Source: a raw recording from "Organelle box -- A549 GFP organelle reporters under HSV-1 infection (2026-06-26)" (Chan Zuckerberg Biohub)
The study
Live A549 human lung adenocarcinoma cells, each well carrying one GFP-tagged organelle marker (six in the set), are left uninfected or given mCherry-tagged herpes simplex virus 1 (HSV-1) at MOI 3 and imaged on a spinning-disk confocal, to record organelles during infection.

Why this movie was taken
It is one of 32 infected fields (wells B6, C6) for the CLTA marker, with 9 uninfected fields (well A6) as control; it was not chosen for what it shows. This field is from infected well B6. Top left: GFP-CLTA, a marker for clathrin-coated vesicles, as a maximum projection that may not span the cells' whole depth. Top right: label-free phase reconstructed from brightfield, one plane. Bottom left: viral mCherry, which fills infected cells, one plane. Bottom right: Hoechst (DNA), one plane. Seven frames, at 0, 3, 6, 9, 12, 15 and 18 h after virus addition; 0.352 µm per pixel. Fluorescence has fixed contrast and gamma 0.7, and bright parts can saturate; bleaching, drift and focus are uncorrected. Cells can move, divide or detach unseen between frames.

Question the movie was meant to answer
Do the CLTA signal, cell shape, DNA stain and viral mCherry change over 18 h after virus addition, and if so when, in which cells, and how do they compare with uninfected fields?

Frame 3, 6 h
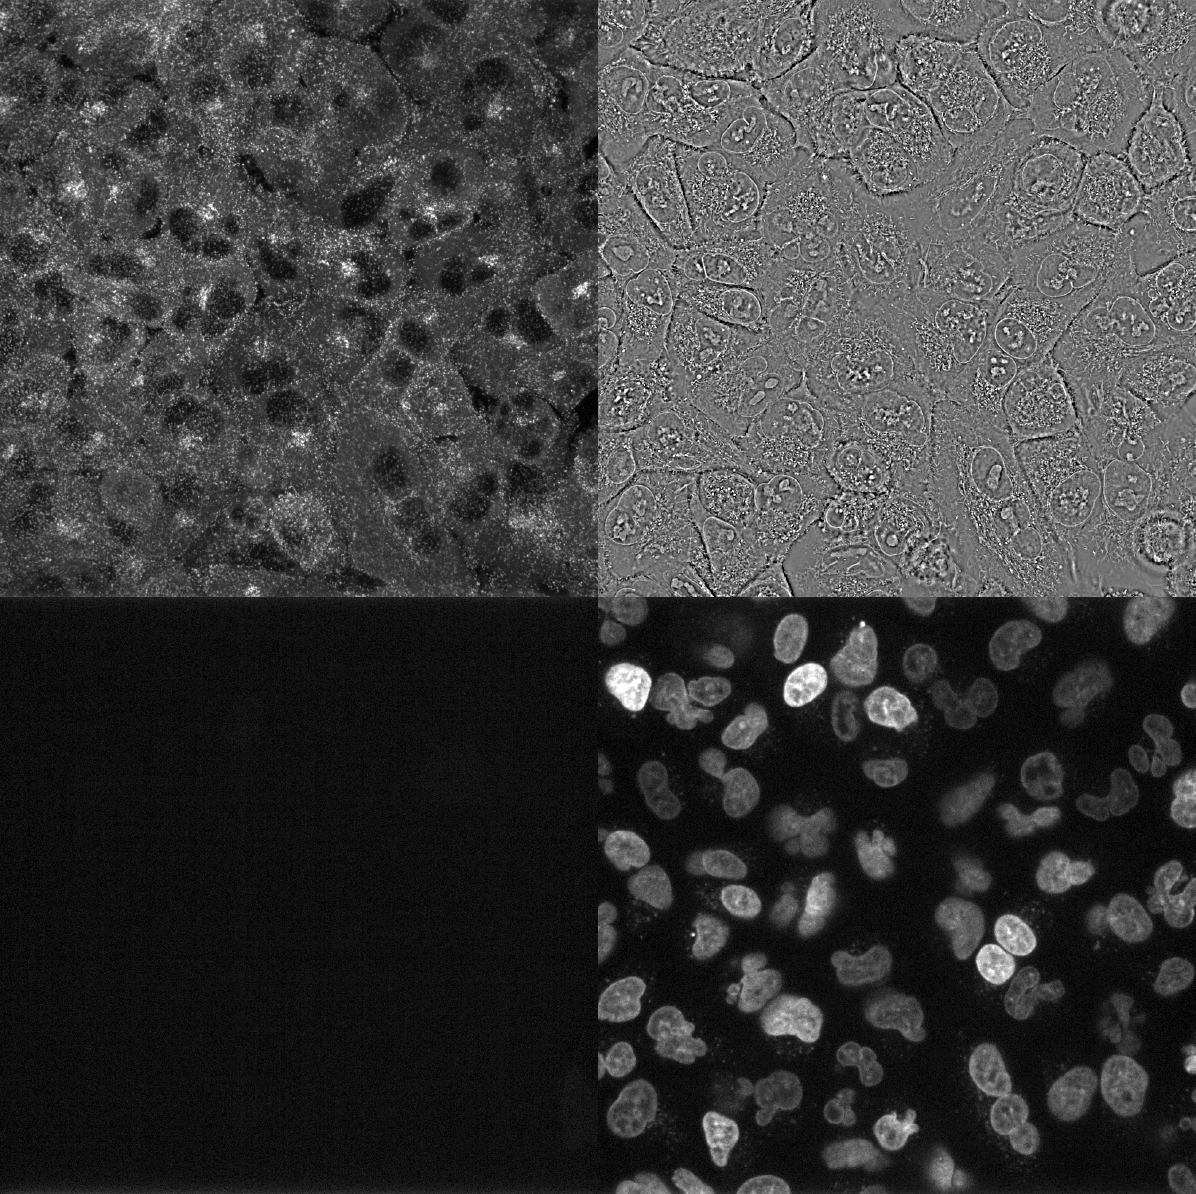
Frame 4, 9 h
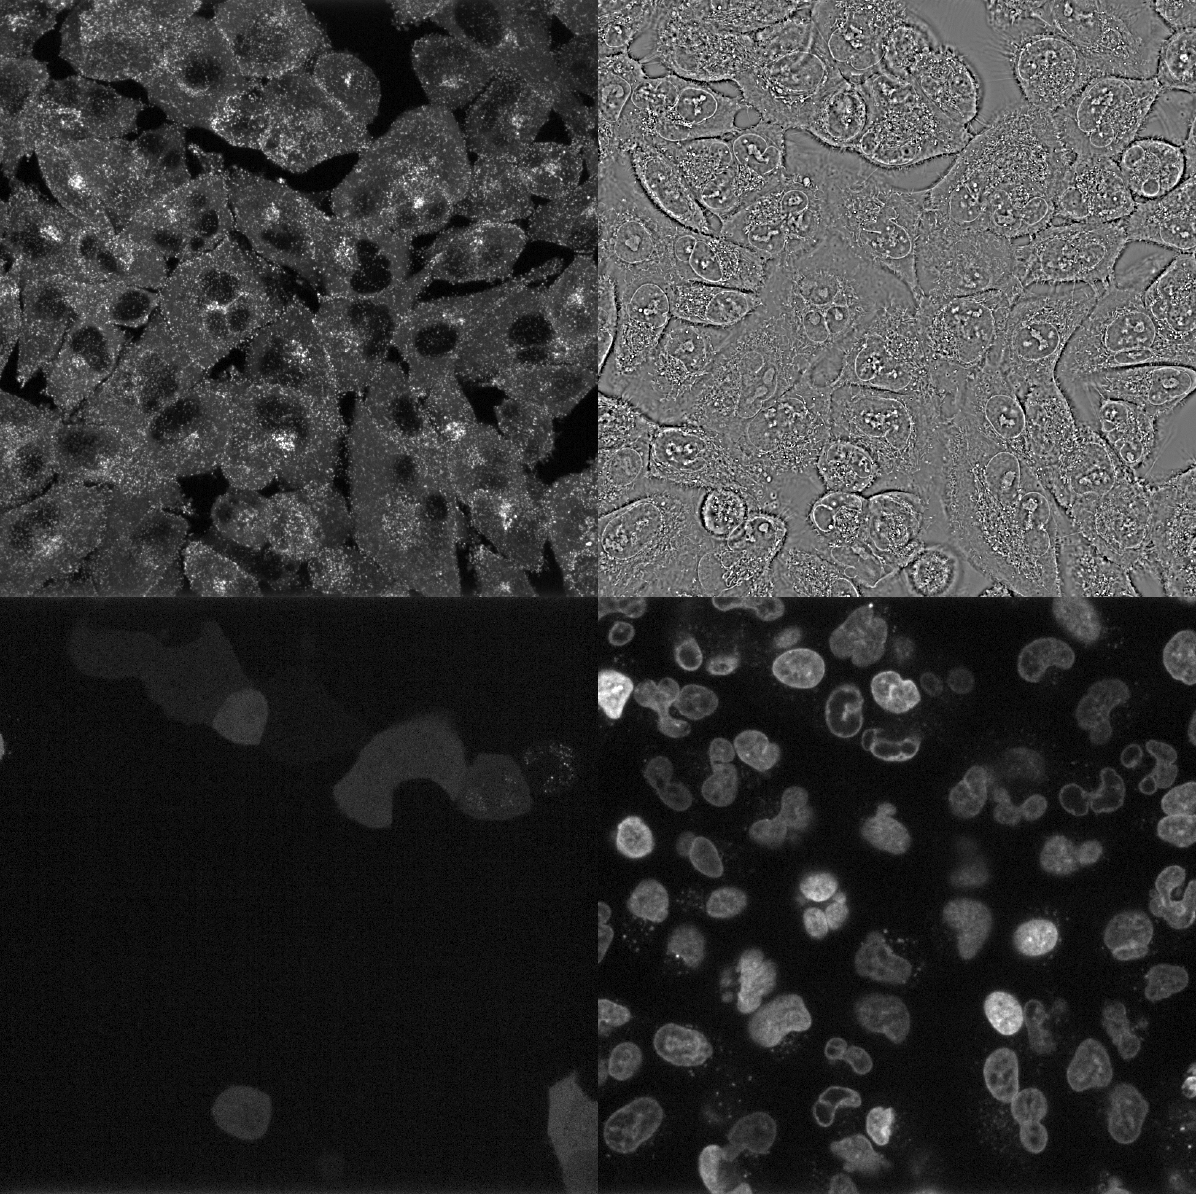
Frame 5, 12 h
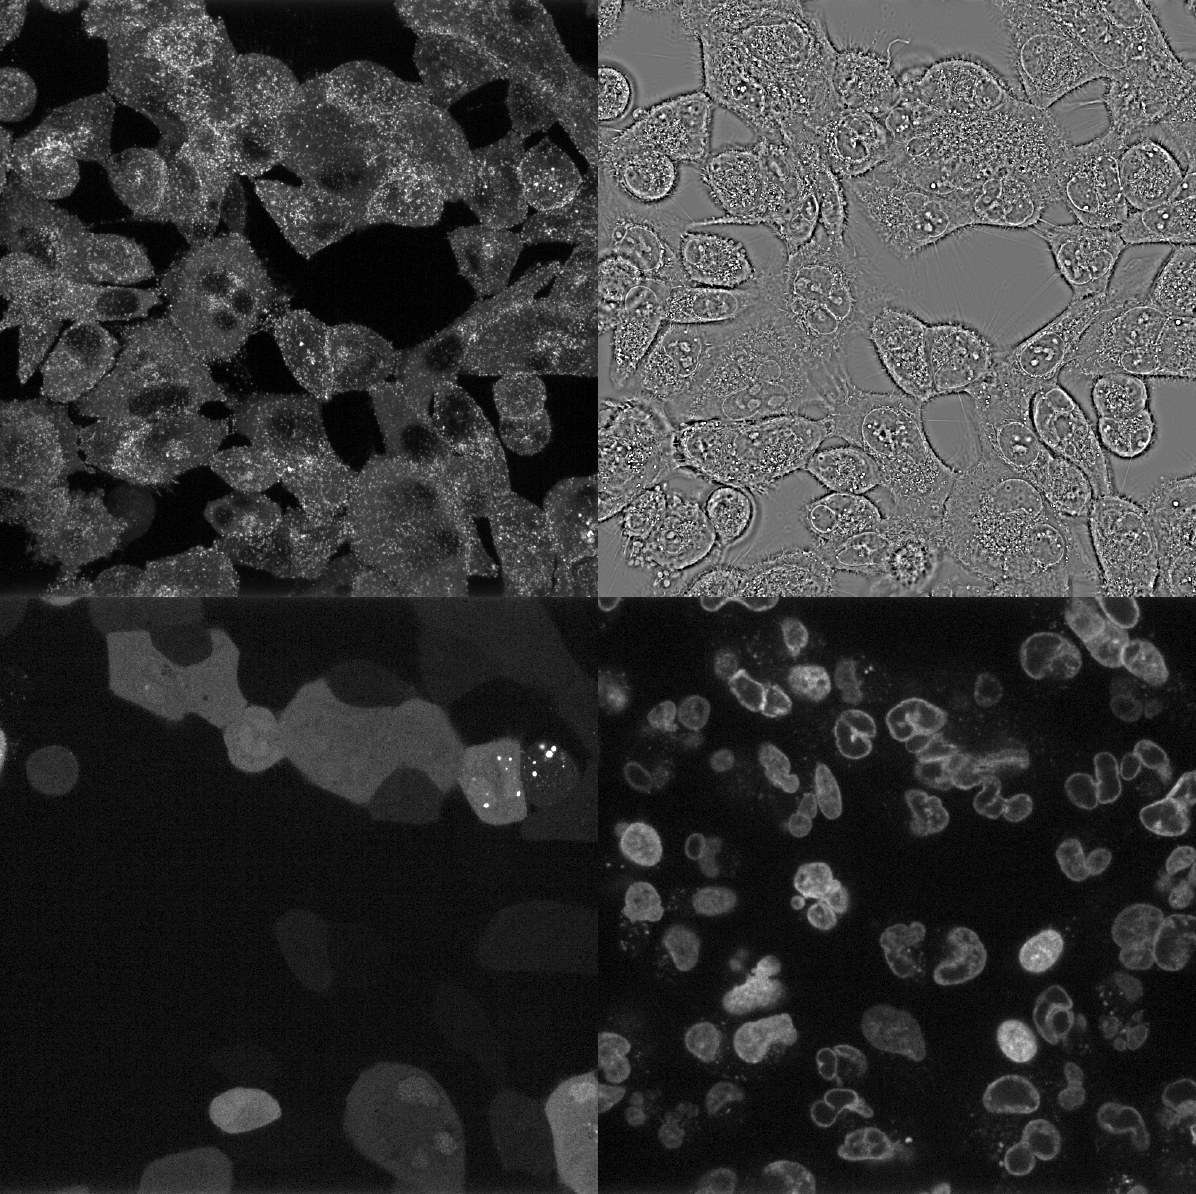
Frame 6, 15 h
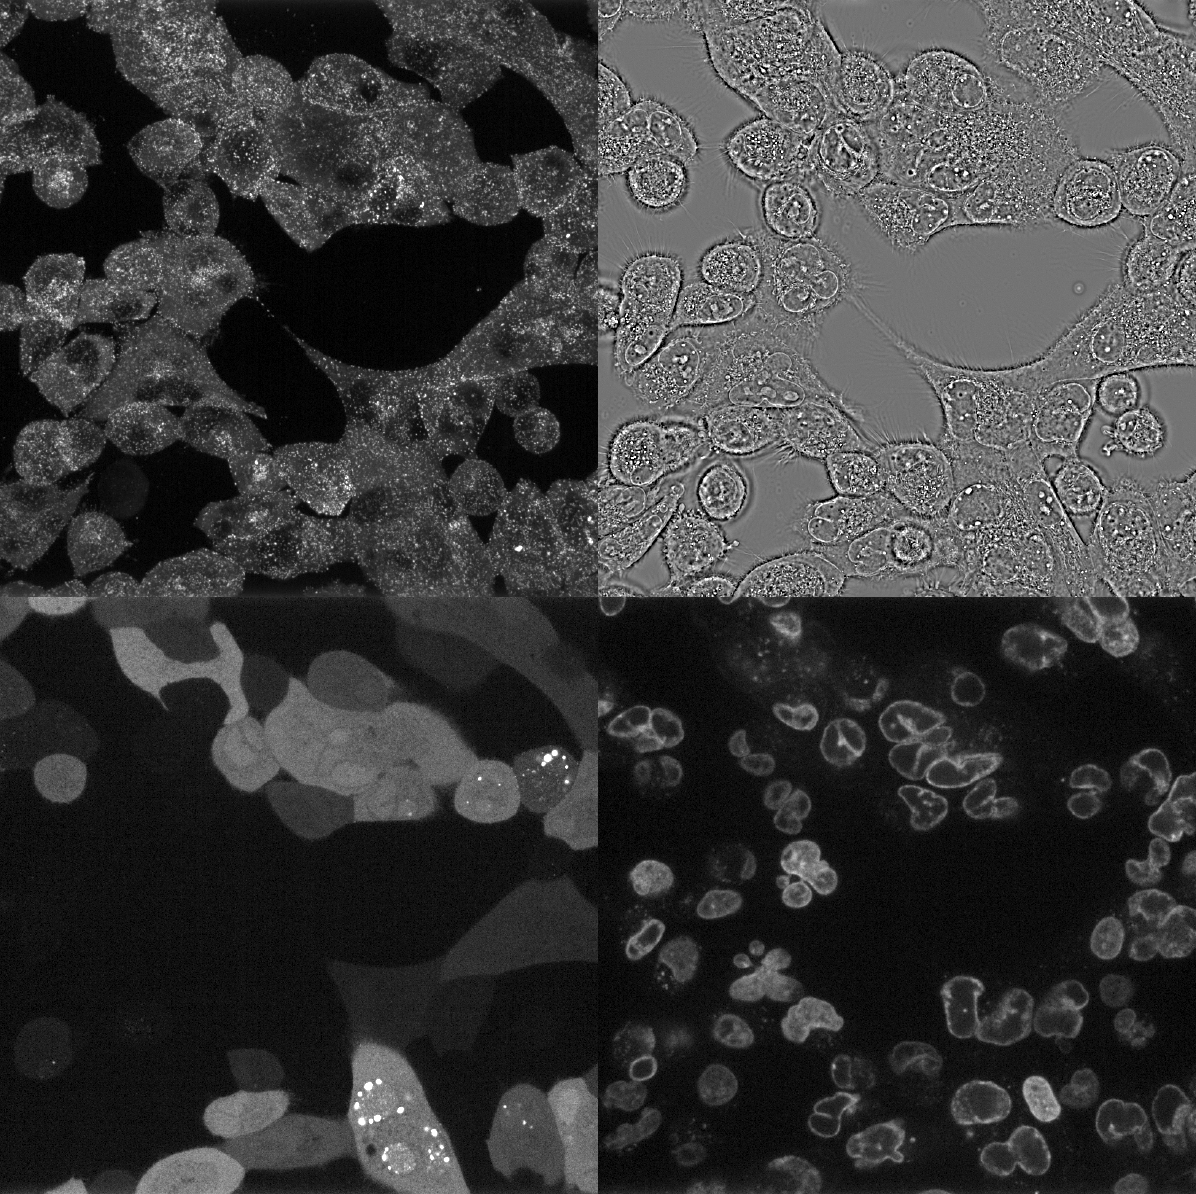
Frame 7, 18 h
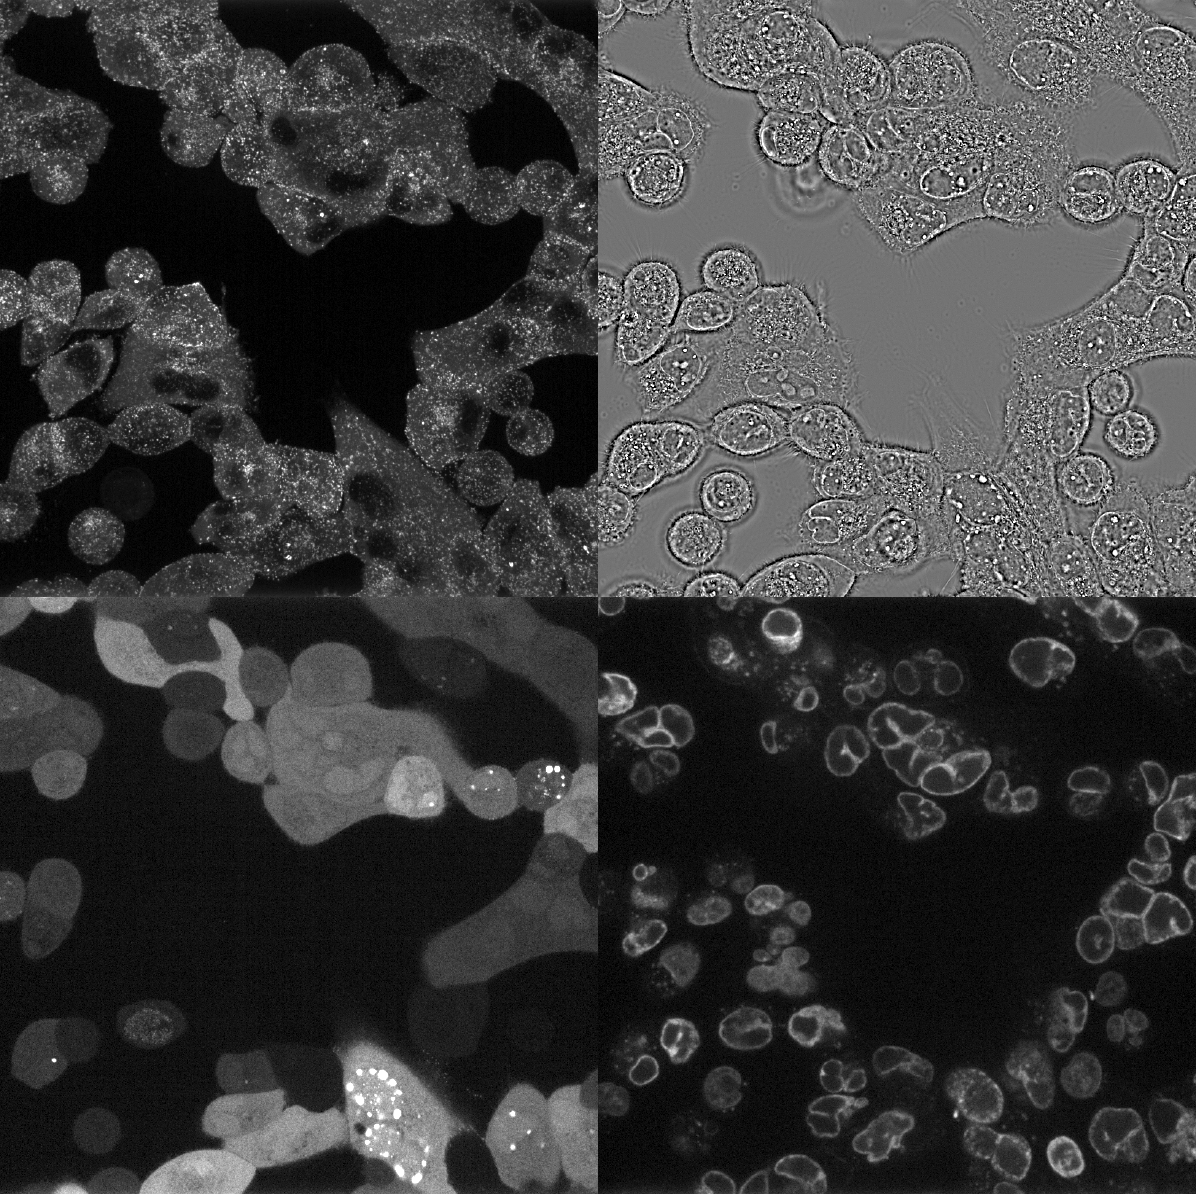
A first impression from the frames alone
Viral mCherry coarsens from fine puncta into few bright bodies in cells with little diffuse signal, while brighter cells stay mostly diffuse. Seen: at 9 h one upper-right cell holds many fine mCherry puncta on a very weak diffuse background, and its neighbour has more diffuse signal and weaker puncta. By 12 h both hold fewer, brighter bodies, and the dim cell keeps conspicuous ones to 18 h. The neighbour's bodies look less prominent at 15 h although its diffuse signal stays. The upper multinucleated and upper-left cells reach higher diffuse mCherry with few or no comparable bodies. Inference: a single concentration threshold for aggregation does not explain this. Cells may differ in infection stage, expressed viral partners or protein quality control, or a few incoming genomes may seed sites. Fewer but brighter bodies would fit merging or ripening, but 3 h intervals and one plane cannot show it.

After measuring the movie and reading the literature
Viral red protein gathers into nuclear bodies
In some herpes-infected lung cells (5 of 8 cells followed that already showed dots at 9 hours) the virus's red protein goes from many fine dots, mainly in the nucleus, to fewer and brighter ones, much like the clumps already known for herpesviruses with a fluorescently tagged capsid protein.

What cannot be tested comes first. One plane every 3 h cannot show merging, the record does not name the tagged protein, and an automated test of bodies against diffuse level failed its own null in bright nuclei at 15-18 h. Mechanism is therefore inference.

The two named cells do what the reader describes. In the dim cell all 25 puncta at 9 h lie in the Hoechst mask, and 18 of 23 in its neighbour. By 12 h each has about ten strong bodies, and in the dim cell two bodies hold 84% of the body light. In-plane body light rises at least six-fold, but total mCherry rises about five-fold too, so the body share is similar (0.34, then 0.44). The bodies grow along with viral protein. Later the nuclear placement weakens: 7 of 18 maxima in the dim cell lie in the mask at 18 h. The neighbour loses bodies while rounding and shrinking, so focus may explain that fall.

The same fine-to-coarse change appears by eye in 3 of 6 punctate cells followed in three other infected movies, one in each; the others are coarse early, appear late, or fade into bright diffuse signal. With the named pair, 5 of 8 followed cells with visible dots or early bodies coarsen. Those cells were chosen by eye. Two uninfected movies show no such spots at 6-18 h.

The contrast with brighter cells holds for the cells named: the upper multinucleated and upper-left cells stay almost free of bodies. It is not a rule, since a bright lower cell, omitted by the reader, carries the largest body load of seven boxed cells. So diffuse level alone does not predict bodies in these cells, but no inverse relation can be claimed.

Could processing cause it? The mCherry is a single unaveraged slice, not a projection, so moving bodies or rounding cells can change counts. Fixed contrast saturates the brightest bodies, so their light is underestimated, and reduced image size could blend close puncta. None of these creates bodies only in infected movies.

The nearest opened paper, Nagel et al. 2012, reports grainy nuclei then aggregates with fluorescent VP26 in HSV-1, depending on tag, cell type and stage. Left as possibly new are same-cell live tracking in A549 and bodies in a dim cell while brighter ones lack them. I judge it a new case of a known kind. Whole-cell diffuse filling, and bodies outside nuclei, speak against a simple capsid-tag reading. Z-stacks, short intervals, unsaturated data and the tag's identity would decide.

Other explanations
1. Soluble or fused mCherry trapped in chaperone-rich or other nuclear condensates: about 20%. For: nuclear position, diffuse filling. Against: VICE domains form at 2-3 h at MOI 10, bodies here are first clear at 9 h. Not testable without a marker.
2. Merging or ripening: a possible route within the main explanation, not excluded and not shown. In-plane body light rises 6-fold (A) and 10-fold (B) from 9 to 12 h, so visible puncta merging without new material is unlikely, but out-of-plane puncta could enter the plane. Needs z-stacks every few minutes; cannot be run.
3. Focus, single plane, rounding: likely contributes to falls in count after 12 h (B shrinks); about 10% as the main cause of apparent coarsening.
4. Phagocytosed or neighbouring material, or dying cells: possible for cell 5 in C_6_13, which looks like a cell within or over another; about 5%.
5. Mixed virus stock or co-infection giving punctate and diffuse cells: about 5%, untested.
6. Camera noise, autofluorescence: excluded for strong bodies by the 9 h null and uninfected movies.

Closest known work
NEAREST: PMC3432071 (Nagel 2012, opened). Same: HSV-1 with fluorescent VP26, nuclei classed none/single/grainy/aggregate over time, aggregates depend on tag, cell type and stage. Differs: fixed Vero cells at MOI 10, tag known. Left as new: the same living cell followed from fine to coarse, in A549, and bodies in a dim cell while brighter ones lack them; I saw no such comparison in the passages read.
PMC5977239 (opened): says aggregates are a persistent problem of GFP/YFP-VP26, reduced but not eliminated by monomeric tags; its own HSV-2 mNeonGreen virus had none.
PMC3116869 (opened): pseudorabies VP26-mRFP, puncta first nuclear then cytoplasmic; neurons, another virus.
PMC2752995 and PMC12204162 (opened, passages): VICE/nuclear protein-rich foci in HSV-1 infection; marked by endogenous proteins, not a viral fluorophore.
PMC2913958 (not opened, abstract): mutant VP26 gives nuclear capsid aggregation.

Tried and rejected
- Rank correlation of body load with diffuse level: withdrawn as evidence of a positive relation, because the negative-contrast null is as large in bright nuclei at 15-18 h. No inverse relation was detected either, but the test is too weak to exclude one.
- Automatic nuclear enrichment of all spots: not enriched overall (e.g. main 0.47 in nuclei against 0.50 of area at 12 h); cell edges are picked up.
- Low-threshold peaks in bright cells equal the null: not used. C's maxima at 15-18 h are also below or near its null at low thresholds (56 at >60; negatives 66 at >45), so C rests on integrated light, saturated pixels (347, 673) and the overlay.
- Phase, CLTA and Hoechst at bodies did not differ clearly from other nuclear points.
- My earlier statements that the sequence is clear only in the two named cells, and that 9-12 h brightening holds in three other fields, were not counted; a check replaces them.
- First segmentation returned nothing.

